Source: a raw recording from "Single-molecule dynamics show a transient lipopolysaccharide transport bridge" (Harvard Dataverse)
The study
The authors image single dye-labelled subunits of the LPS transport machine (LptA to LptE) in bacteria, inferred to be live Escherichia coli. The machine carries LPS from the inner to the outer membrane.

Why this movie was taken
It is one of many recordings in an arabinose series (labels 0, 1, 5, 15, 30; concentrations unknown), here label 1. Arabinose induces LptC(G153R), a mutant with disrupted binding to LptA. Yellow to white is labelled LptC, the inner-membrane-anchored subunit; the tag, the dye and whether the labelled copy is wild-type or mutant are not stated. Blue is one inverted phase-contrast still taken about 24 s earlier and repeated, so it cannot show change and may be offset. TIRF lights only the cell side next to the coverslip. 150 frames, 0.10 s apart, 0 to 15.2 s: the start of a 51 s recording. The crop is 30.7 µm wide, 0.080 µm per pixel, smoothed, background-subtracted, with fixed contrast and no bleach or drift correction. Spots can vanish by bleaching, blinking or leaving the lit zone; some may be dye on glass. No stimulus during filming.

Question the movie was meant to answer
How do LptC molecules move in cells given this dose of arabinose?

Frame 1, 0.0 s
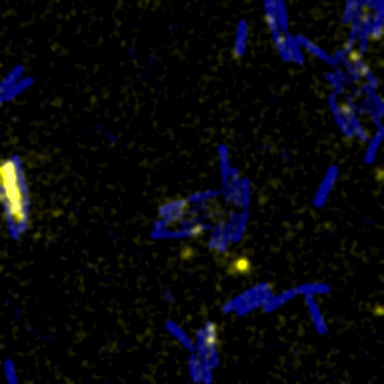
LptC sits in the inner membrane, anchored by a single helix, with its periplasmic domain passing LPS to LptA. In *E. coli*, the ATP-driven LptB2FG complex extracts LPS from the inner membrane and pushes it through LptC and along an LptA bridge to LptD/E in the outer membrane. An LptC held in a complete bridge should barely move, because it is tied to an outer-membrane protein that is itself nearly stationary. An LptC free of the bridge should wander through the fluid inner membrane, so its motion reports on whether bridges are intact. LptC(G153R) grips LptA poorly, so at this arabinose dose it may compete for LptB2FG sites and leave more LptC unbridged.

At the start, labelled LptC is sparse: many rods show no clear spot, while a few in the clusters carry one or two faint ones, consistent with single or few molecules. One cell is an outlier, saturated along most of its length. It has probably taken up dye nonspecifically, as a damaged cell might, or it is heavily labelled; either way, individual molecules cannot be followed there. The brightest isolated spot lies outside any cell outline and is probably dye on glass. One frame cannot separate bridged from free LptC; persistence and displacement must do that.

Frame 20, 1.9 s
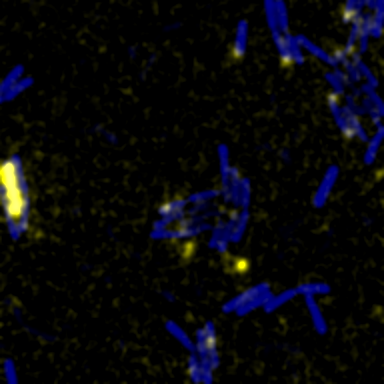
Labelled LptC appears to behave in at least two ways. In most cells it seems mobile. The clearest case is one rod at the lower side of the central cluster, where an LptC spot drifts about 1.3 µm along the rod, in one direction, from 1.2 to 1.9 s. Such frame-by-frame progress is hard to explain by blinking or bleaching and suits unbridged LptC wandering in the inner membrane. In the upper cluster, spots appear and fade at different places too quickly to link.

In the lower cluster, two spots about 0.9 µm apart draw together and overlap as one brighter spot from 0.6 to 1.2 s. The brightness then drops by nearly half in one step, and a single spot stays within about 0.2 µm to 1.9 s. One of two molecules probably bleached or left; the one remaining is a candidate for LptC held in a bridge or on LptB2FG. The meeting itself probably reflects chance proximity.

One spot stays at the pole of an isolated rod throughout, varying in brightness. Its position scatters no more than dye on the glass does, so it could be rigidly bridged LptC or simply dye beside the cell. The bright off-cell spot has not moved, ruling out appreciable stage drift. The spots do not reveal which LptC carries the mutation.

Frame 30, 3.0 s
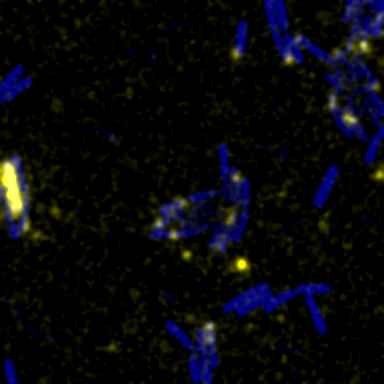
Labelled LptC gives its first lasting hold in the lower cluster. The spot left after the overlap has stayed within about 0.2 µm from 1.3 to 3.0 s, and at 2.4 s a second LptC joins it nearer the rod end; both persist to 3.0 s, about 1 µm apart. A free inner-membrane protein would usually leave such a patch in 1.7 s, so the first molecule may be held in a bridge or on LptB2FG. It still creeps more than dye fixed on glass would, so slow, confined diffusion is also possible. The pair's separate positions favour the earlier overlap being chance proximity.

Mobile LptC appears in the lower rod of the central cluster, where the drifting signal reaches about 0.8 µm farther along by 3.0 s, with brief gaps that leave room for a replacement. In the upper cluster, LptC signal lies roughly 1 µm farther along one rod than at 1.9 s, but it is lost at 2.4 s, so one molecule could have replaced another. The polar LptC still holds its place. The off-cell spot dims at 2.1 s and recovers in place, showing that fading here need not mean movement out of the lit zone.

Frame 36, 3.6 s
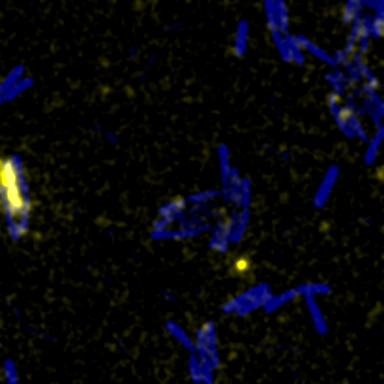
Fewer labelled LptC molecules are visible by 3.6 s, with losses in several separate cells. Near the centre, LptC at one rod end brightens at 3.1 s and then fades, while a spot at the far end of the neighbouring group shows at 3.2 to 3.4 s and then dims. Diffusion out of the lit side could explain each loss, but so could bleaching or blinking; a dim off-cell spot also flickers off and on in place.

In the lower cluster, the long hold ends: its LptC stays put until 3.4 s and is gone at 3.5 s, without seeming to move away first. That makes a stay of about 2.1 s in every frame since 1.3 s, the strongest candidate so far for LptC held in a bridge or on LptB2FG, and the abrupt end suits bleaching or blinking. Its partner nearer the rod end is lost at about the same time, with only faint signal by 3.6 s.

In the upper cluster, LptC is steady until 3.3 s, then lies about 0.7 µm away by 3.6 s, which suits a mobile molecule or exchange with another. The polar LptC dims without leaving its place.

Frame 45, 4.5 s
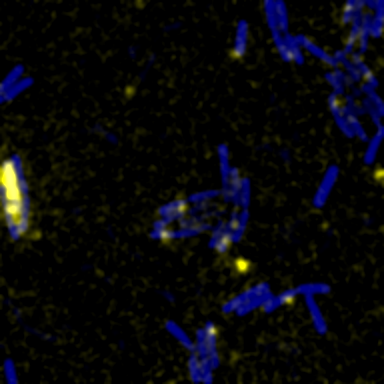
The pool of detectable LptC has not simply been running down: by 4.5 s signal shows again in several cells, including both ends of the central cluster and a rod in the chain below it, where LptC appears abruptly. This weakens bleaching as the main cause of the dip at 3.6 s and favours molecules diffusing back to the lit side, or blinking. Off-cell spots also dim and brighten in place, so return alone does not prove movement. Better evidence of movement comes from the lower rod of the central cluster, where LptC drifts about 1 µm toward the rod end from 3.8 to 4.5 s, as a free inner-membrane protein would.

LptC in the lower cluster looks more restrained, staying within about 0.2 µm of one rod end from 4.2 to 4.5 s, close to the faint signal at 3.6 s. A bridge or polar confinement could do this.

In the upper cluster, LptC signal trades brightness between two sites 1.1 to 1.4 µm apart, both occupied at 3.6 and 4.2 s, so the move seen there by 3.6 s could be two molecules alternating. The polar LptC stays near its pole.

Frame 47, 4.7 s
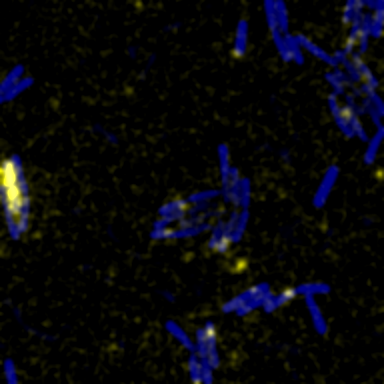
Labelled LptC gives two contrasting behaviours here. In the rod of the chain below the central cluster, LptC shifts about 0.5 µm, roughly across the cell's width, between 4.5 and 4.6 s, then holds nearly still to 4.7 s while brightening. That suits a molecule wandering freely and then pausing, perhaps as it engages LptB2FG or a bridge, but one step and one short pause cannot show capture, and a second molecule could have replaced the first.

In the lower cluster, LptC stays within about 0.25 µm of the rod end, extending its stay to 0.5 s. This strengthens the case for restraint there, though polar confinement remains possible.

In the upper cluster, the signal passes between the two sites roughly 1 µm apart, with faint signal at both at 4.6 s. Motion blur or two alternating molecules would each explain this. The bright off-cell spot dims by 4.7 s, so simultaneous fading in the central cluster is not evidence of diffusion.

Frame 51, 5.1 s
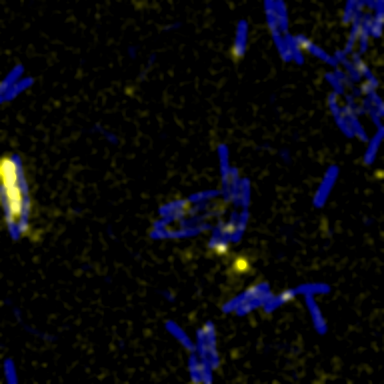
Several labelled LptC molecules now look restrained at once. In the lower cluster, LptC holds within about 0.1 µm of its 4.7 s position until 4.9 s, a stay of about 0.7 s. By 5.0 s the signal is about half as bright and lies roughly 0.3 µm away, where it remains at 5.1 s. That could be a small slip of one molecule or its replacement by another. In the chain rod, LptC stays within about 0.5 µm, extending its pause, while a second signal about 1.5 µm away lasts only 0.2 s. One cell may therefore contain both held and free LptC.

In the central cluster, LptC shows inside at 4.8 s, where it had flickered at 4.4 s, as signal at the rod end fades. Both sites are occupied at 5.1 s, and a 1.5 µm hop in 0.1 s would be very fast for a membrane protein, so two molecules are likelier.

These stays fit bridges or LptB2FG binding, but slow free diffusion could match the shorter ones.

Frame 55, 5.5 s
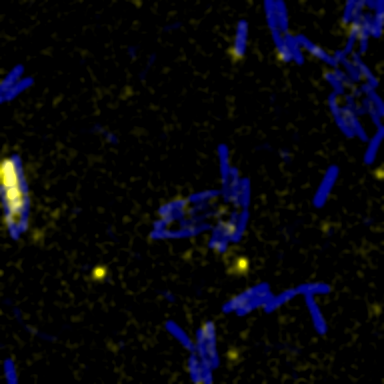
Labelled LptC shows both lasting and sharply ending stays here. In the central cluster, the LptC that appeared inside at 4.8 s keeps within about 0.2 µm through 5.5 s, while the spot at the rod end fades after 5.1 s. The inner spot's persistence supports two separate molecules and makes it a bridge candidate less dependent on polar confinement, though its brightness varies.

In the chain rod, LptC is lost between 5.1 and 5.2 s with no clear reappearance. Bleaching or blinking would do this, as would release and diffusion out of the lit side, so the loss does not report unbinding.

In the upper cluster, LptC signal is lost at 5.2 s, then returns about 0.8 µm along the rod, again suiting either free motion or two molecules. The lower-cluster rod end keeps signal within about 0.3 µm throughout, weakening to a faint spot by 5.5 s.

A bright spot appears far from cells at 5.5 s, at a site that showed faint dye at 1.2 s. It is probably dye on the glass unblinking, so sudden arrival need not involve membrane movement either.

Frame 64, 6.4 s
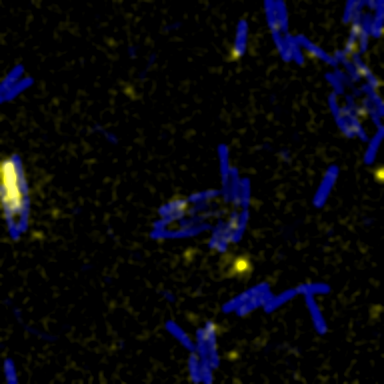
Labelled LptC again looks restrained at the lower cluster's rod end. The site is dark at 5.6 and 5.7 s, then holds LptC within about 0.2 µm in every frame from 5.8 to 6.4 s. A small free inner-membrane protein would typically wander several times farther in 0.6 s, so tethering in a bridge or to LptB2FG is plausible. The dark gap means it need not be the molecule seen at 5.5 s, and the rod end's curvature could still mimic tethering.

In the upper cluster, two LptC spots 1.1 to 1.7 µm apart coexist from 5.8 to 6.1 s, one shifting about 0.4 µm after 5.8 s. They are two molecules, but both sites are dark by 6.3 s, too soon to classify either. New signal then appears about 5 µm away, too far for the same molecules.

The central candidate fades by 5.7 s, with only faint signal returning nearby, so I would weaken it. The polar spot dims and returns in place. The 5.5 s off-cell arrival is gone by 5.7 s; because faint dye had shown at that site before, it was probably a blink of dye on the glass.

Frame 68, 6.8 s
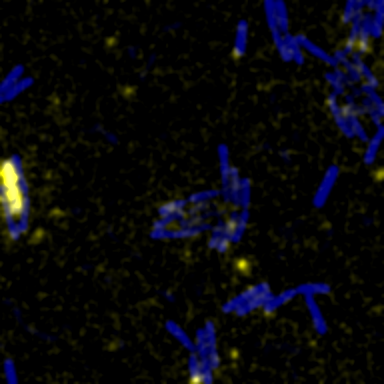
Labelled LptC ends one stay and starts another elsewhere. In the lower cluster, signal at the rod end drops sharply by 6.5 s, with no spot seen moving along the rod. Bleaching or blinking of a held molecule explains this, but so would release and rapid escape from the lit side. LptC then appears about 4 µm away at the opposite end of the cluster, too far for the same molecule in 0.1 s, and stays within about 0.25 µm through 6.8 s while brightening. It may be bridge-held, but it too sits near a rod end.

In the central cluster, inner LptC stays within about 0.3 µm for 0.4 s, while separate LptC about 1.7 µm away at the rod end peaks around 6.6 to 6.7 s, then dims. Neither stay is long enough to exclude slow free motion.

In the upper cluster, LptC sites keep switching, so molecules cannot be linked confidently. The polar LptC dims at 6.6 s and recovers in place, as before.

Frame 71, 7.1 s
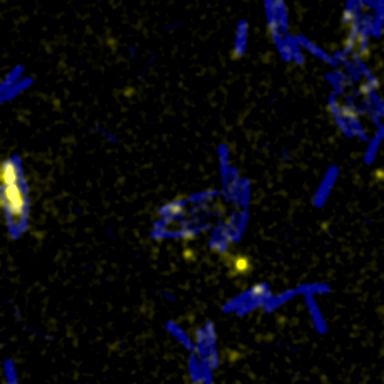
Labelled LptC ends one candidate stay and begins others. In the lower cluster, LptC at the rod end dims in place at 6.9 s and is gone by 7.0 s. Its roughly 0.3 s stay is too short to tell a bridge from slow free motion, so I would drop my 6.8 s suggestion that it may be bridge-held. Bleaching, blinking or escape from the lit side could each explain the loss.

In the central cluster, LptC near the far rod end brightens at 6.9 s and keeps within about 0.2 µm to 7.1 s, while the inner LptC fades, with only weak signal lingering nearby. In the packed rods beside the chain, LptC appears clearly at 7.0 s and barely shifts by 7.1 s. Both may have paused on LptB2FG or a bridge, but they need longer stays.

In the upper cluster, one site keeps signal throughout, more than 2 µm from another that brightens at 7.0 s, so these are separate molecules. An off-cell spot also brightens abruptly by 7.1 s, so sudden appearance still does not prove diffusion.

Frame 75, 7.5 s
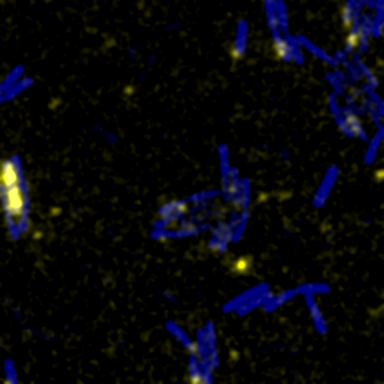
Labelled LptC gives better evidence here for switching between restraint and free movement. In the packed rods beside the chain, LptC shifts under 0.2 µm from 7.1 to 7.2 s, then becomes a faint, spread signal at 7.3 s and is gone by 7.4 s. A fixed, blinking molecule should dim without spreading, so release from a partner such as LptB2FG is plausible, although one blurred frame cannot prove it. The roughly 0.2 s stay no longer supports a stable bridge.

In the central cluster, LptC near the far rod end blurs at 7.2 s, refocuses about 0.7 µm away at 7.3 s and then stays within about 0.3 µm. This suits a free molecule pausing, or two molecules exchanging. LptC in the neighbouring upright rods holds within about 0.25 µm from 7.2 to 7.5 s, still too briefly to identify a bridge.

The polar LptC brightens in place. An off-cell spot disappears at 7.2 s and returns at the same site at 7.4 s before vanishing again, so blinking still limits what disappearance can mean.

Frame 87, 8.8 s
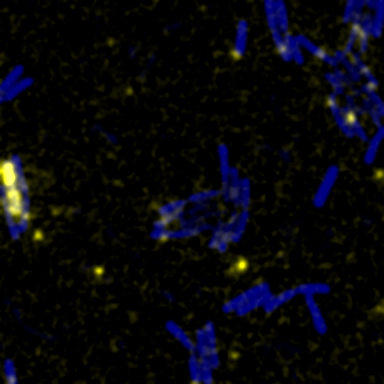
Labelled LptC in the upright rods of the central cluster stays in one neighbourhood without being fixed. The signal there since 7.2 s is still within about 0.4 µm at 8.6 s, is briefly lost at 8.3 s, and is gone by 8.8 s. Within that patch it moves about as much from frame to frame as labelled LptC in other cells, and far more than dye on glass, so it looks like slow wandering in a confined area rather than a bridge. Successive molecules in packed cells remain possible.

At the chain junction, LptC drifts about 0.5 µm in one direction from 8.2 to 8.5 s, then is lost, as a free molecule leaving the lit side would be.

At the central cluster's left end, two LptC spots about 1.1 µm apart coexist at 8.2 and 8.3 s. The first then fades while the second drifts about 0.5 µm by 8.6 s, so the apparent jump between them is exchange, not one fast molecule.

One upper-cluster site sharpens by 8.8 s, perhaps through slower motion or a new molecule. The lower-cluster signal is gone by 8.0 s. Dye returns at the off-cell site lit at 5.5 s and sharpens in place, so sharpening alone cannot show capture.

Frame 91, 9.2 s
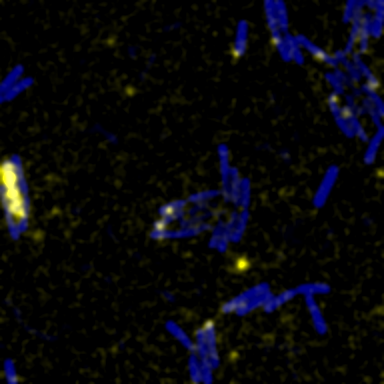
Labelled LptC again divides into slow drifters and held-in-place signals, and no stay here is long enough to identify a bridge. At the central cluster's left end, LptC keeps within about 0.5 µm from 8.9 to 9.2 s, while a second spot sharpens about 1.5 µm away, so at least two molecules share that end.

In the paired rods near the polar spot, LptC signal moves roughly 0.8 µm by 9.1 s, disappearing midway, which suits free motion or replacement. LptC on the thin rod linking to the upper cluster instead returns within about 0.2 µm. The spot that sharpened at 8.8 s dims again, so capture there looks less likely.

A lower-cluster rod end gains LptC signal in place. LptC does not clearly return to the upright rods. In the saturated cell, the label's pattern changes between frames, so it may be partly mobile, though blinking could mimic this.

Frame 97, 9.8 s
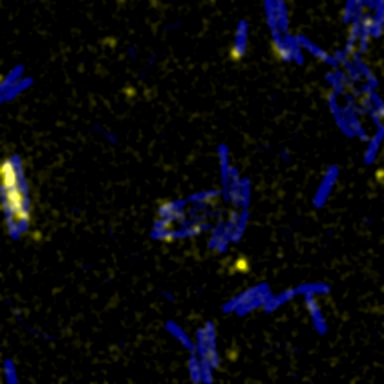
Labelled LptC shows several short holds at once. At the central cluster's left end, one LptC dims at 9.3 s, recovers in place and stays within about 0.3 µm until 9.7 s. A second, about 1 µm away near the rod end, creeps under 0.5 µm from 9.3 to 9.8 s, and a third lies about 1.5 µm on the other side. All three coexist from 9.4 to 9.7 s, so this end holds at least three molecules. They may be tethered to LptB2FG or a bridge, but slow free motion is not excluded.

LptC on the thin linking rod has been visible within about 0.4 µm in every frame from 8.5 to 9.7 s, making it a better restraint candidate than at 9.2 s, although it moves more than fixed dye and site reuse is possible. Lower-cluster LptC holds its rod end until 9.5 s, then fades without a visible departure.

In the packed chain rods, LptC signal spreads, focuses and shifts about 0.5 µm before vanishing by 9.8 s, which suits freer motion or exchange. The polar LptC persists. An off-cell spot shows only at 9.3 and 9.4 s, so brief appearances still need not be membrane diffusion.

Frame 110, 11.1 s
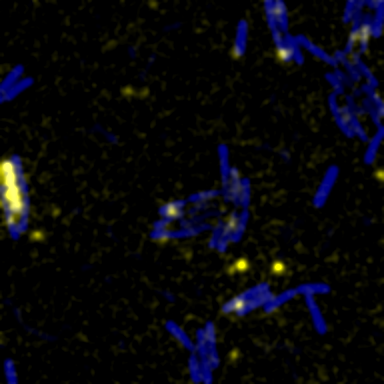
Labelled LptC gives its second long hold, after the lower cluster's, in the paired rods near the polar spot. Signal sits within about 0.3 µm of a rod end in every frame from 9.8 to 11.1 s and sharpens late. Free LptC should usually leave such a patch within this time, so LptB2FG or a bridge may hold it. The rod end's confinement or dye beside the cell remain alternatives.

The central cluster's left end also keeps LptC within about 0.4 µm from 10.2 to 11.1 s, brightening in place. Its lower neighbour drifts about 0.6 µm by 10.4 s, fades and returns nearby. In the upright rods, one LptC signal shifts about 0.7 µm between 10.4 and 10.7 s, while another, initially about 2 µm away, dims at 10.9 s and recovers in place, suggesting freer and held molecules side by side, or exchange.

In the packed chain rods, LptC is faint at 10.8 and 10.9 s, bright by 11.0 s, and about 0.3 µm farther on at 11.1 s. A bright off-cell spot also appears at 11.0 s, so arrival by diffusion is unproven.

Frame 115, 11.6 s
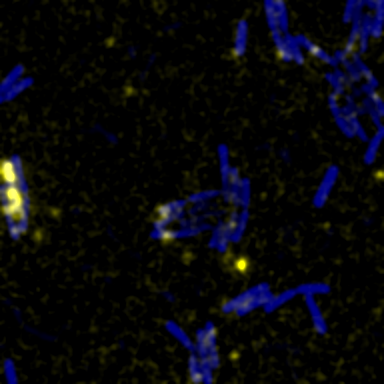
Labelled LptC shows both lasting holds and slow drift here. In the paired rods near the polar spot, LptC stays within about 0.3 µm of the rod end to 11.6 s, dimming slightly, so this restraint has now lasted 1.8 s. In the upright rods, LptC also keeps within about 0.25 µm, dimming at 11.3 s and recovering. LptB2FG or a bridge may hold either, though successive molecules reusing one site remain possible.

At the central cluster's left end, LptC instead creeps roughly 0.6 µm toward the rod end, then spreads by 11.6 s. My earlier case for restraint there therefore weakens: slow free motion or overlapping molecules fit better. Its lower neighbour returns at 11.5 s.

The LptC that brightened in the packed chain rods at 11.0 s stays within about 0.3 µm to 11.5 s, when it dims, and is lost by 11.6 s, more like bleaching or blinking than a visible departure. The off-cell arrival was gone by 11.2 s.

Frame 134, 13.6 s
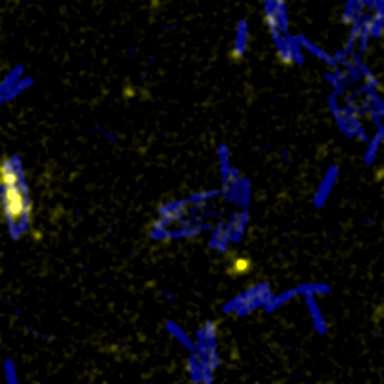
Labelled LptC ends its long hold in the paired rods near the polar spot by moving. After 11.7 s the signal slides about 0.7 µm toward the rod's tip over roughly 0.4 s, fading there by 12.2 s. Release from LptB2FG or a bridge would look like this, although the signal brightens as it moves, so a second molecule may have overlapped. The rod end then stays empty until LptC shows near the tip again from 13.3 to 13.6 s, which may be a return or a fresh molecule.

In the upright rods, LptC shifts roughly 0.4 µm by 11.9 s, stays within about 0.3 µm to 12.6 s, then is lost. A signal nearly 3 µm away at 12.6 s must be another molecule, since both coexist.

Both sites at the central cluster's left end go dark by 12.2 s and are occupied again by 12.8 s. Blinking of held LptC or fresh arrivals could do this; a faint off-cell spot also brightens in place near 13.0 s, then vanishes.

In the saturated cell, bright patches reshape while the displayed signal falls by about a tenth, consistent with many overlapping molecules, some perhaps mobile, and slow bleaching.

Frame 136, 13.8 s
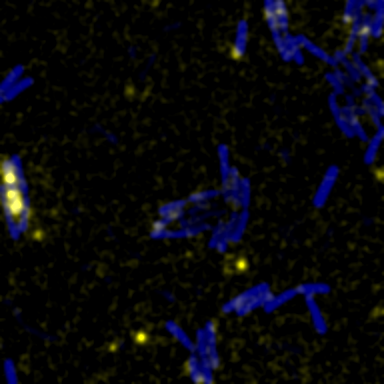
Labelled LptC shows one brief hold and several site changes, but 0.2 s cannot separate bridged from free molecules. At the central cluster's left end, LptC brightens at 13.7 s and stays within about 0.2 µm to 13.8 s, while its inner neighbour keeps a weaker signal. Two molecules seem to occupy this end again, each possibly held by LptB2FG or a bridge, or merely slow.

In the paired rods near the polar spot, LptC at the rod end dims at 13.7 s and is gone by 13.8 s, as signal persists over 2 µm away. No departure is seen, so bleaching, blinking or escape remain open.

In the packed chain rods, the signal is barely above the cell's background in these frames, so it cannot report LptC movement.

LptC appears near the bottom of the lower cluster at 13.8 s, but two off-cell spots appear simultaneously, probably dye landing or unblinking, so arrival by membrane diffusion is unproven.

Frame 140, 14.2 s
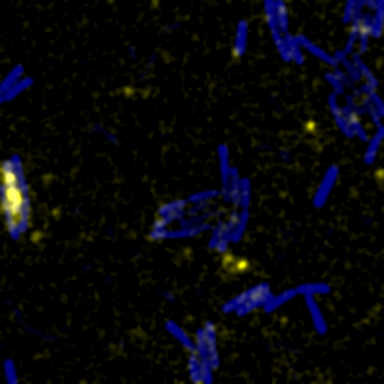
Labelled LptC shows several short holds that end, or flicker, without a visible departure. At the central cluster's left end, LptC brightens by 13.9 s, stays within about 0.2 µm to 14.1 s, then dims in place by 14.2 s. Together with the 13.7 s signal, this makes a hold of roughly 0.4 s. Attachment to LptB2FG or a bridge is possible, but so are slow free motion and confinement by the rod end.

In the upper cluster, one LptC signal keeps within about 0.2 µm from 13.9 to 14.2 s, despite weakening at 14.1 s. Another, over 2 µm away, peaks at 14.0 to 14.1 s and is then lost, so these are separate molecules that could differ in restraint.

The LptC near the bottom of the lower cluster fades after 13.9 s. Meanwhile, both off-cell arrivals from 13.8 s fade in place and a new one appears at 14.2 s, so these losses need not be release or diffusion. The polar LptC persists.

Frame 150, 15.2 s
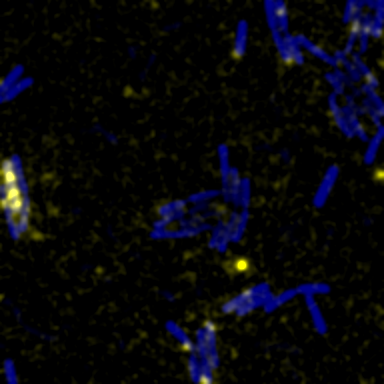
Labelled LptC ends the movie as a mix of short holds and relocations. In the upper cluster, LptC stays within about 0.3 µm from 14.7 to 15.0 s, while elsewhere in that cluster two LptC spots about 1.2 µm apart share a rod group at 14.5 to 14.6 s. In the upright rods, LptC is held similarly, then lost by 15.2 s. LptB2FG or a bridge could hold either, but an off-cell spot also stays put from 14.2 to 14.6 s before vanishing, so stays this short could even be dye on glass.

In the packed chain rods, LptC signal shifts roughly 0.6 µm between 14.7 and 14.9 s, suiting free motion or exchange. The lower cluster regains LptC at separate sites, including its bottom at 15.2 s, arguing against steady bleaching of the whole pool.

Overall, most labelled LptC here moves more than fixed dye does, with a minority of restrained spots. Whether G153R shifts that balance requires many linked tracks compared across doses.

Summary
LptC is anchored in the inner membrane. It takes LPS from LptB2FG and passes it along an LptA bridge to LptD/E, so bridged LptC should barely move while free LptC wanders. Labelled LptC was sparse throughout and mostly mobile. Linked spots in cells moved farther the longer they were followed (mean squared displacement about 0.05 µm² after 0.1 s and 0.26 µm² after 0.8 s), whereas off-cell dye stayed near 0.01 µm². The clearest drifts ran along one rod of the central cluster, about 1.3 µm from 1.2 to 1.9 s and 1 µm from 3.8 to 4.5 s. A minority stayed put: within about 0.2 µm in the lower cluster (1.3 to 3.4 s, and at the rod end from 5.8 to 6.4 s), and within about 0.3 µm of a rod end near the polar spot (9.8 to 11.7 s), before that signal slid toward the tip and vanished. Signal kept returning to 15.2 s, so the detectable pool did not simply bleach away. The brightest off-cell spot kept its place, so stage drift was negligible. The heavily labelled cell dims by about a quarter, which suggests some bleaching there.

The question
At this dose most labelled LptC moves, slowly, at roughly 0.1 µm²/s; linking errors make this only a rough figure. Restrained LptC is the minority, and even the best holds scatter about twice as much as glass-bound dye, so none is proven to be a bridge. Restraint could mean a full bridge, LptB2FG binding alone, rod-end confinement or successive molecules at one site. In *E. coli*, TonB, another inner-membrane protein, is itself confined (PMC5147803), while TolA slows when a colicin links it to the outer membrane (PMC5852019). Off-cell spots that blink show that disappearance is not release. Compared with other fields of the series, spots as still as glass-bound dye made up 11 to 14% of in-cell tracks lasting at least 0.6 s in two fields without arabinose, against 2 to 5% in three fields at this dose, including this one, and 1% in one field at label 5. That is the direction expected if G153R leaves more LptC unbridged, but the fields are few and the labelled copy is unidentified.

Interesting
1. LptC signal recurs at certain rod ends, notably the lower cluster's (0.0, 4.7, 6.4 and 15.2 s). This could mean long-lived transport sites or polar trapping, but curved ends could mimic it. The isolated rod's polar spot lasts throughout and scatters exactly as glass-bound dye does, so it may not be LptC. Confidence is low. Mapping localisations in many cells against a freely diffusing membrane protein and a dye-only control would test it.

2. Two isolated sets of rods show no LptC spot in any frame, though at the clusters' density they should have given more than 50 detections each; the chain rods are also about fourfold poorer. Membrane area therefore does not explain the difference. Labelling or expression may vary between cells; all-or-none arabinose induction is known in *E. coli*, but applies only if the labelled copy is induced. Confidence is moderate for the variation, low for its cause. A reporter of induction in the same cells would test it.

3. The heavily labelled cell's signal becomes patchy by 15.2 s. Nonspecific dye in a damaged cell seems likelier than LptC overexpression. Confidence is moderate for the patchiness, low for its cause. A viability stain and an untagged strain given dye would separate these.

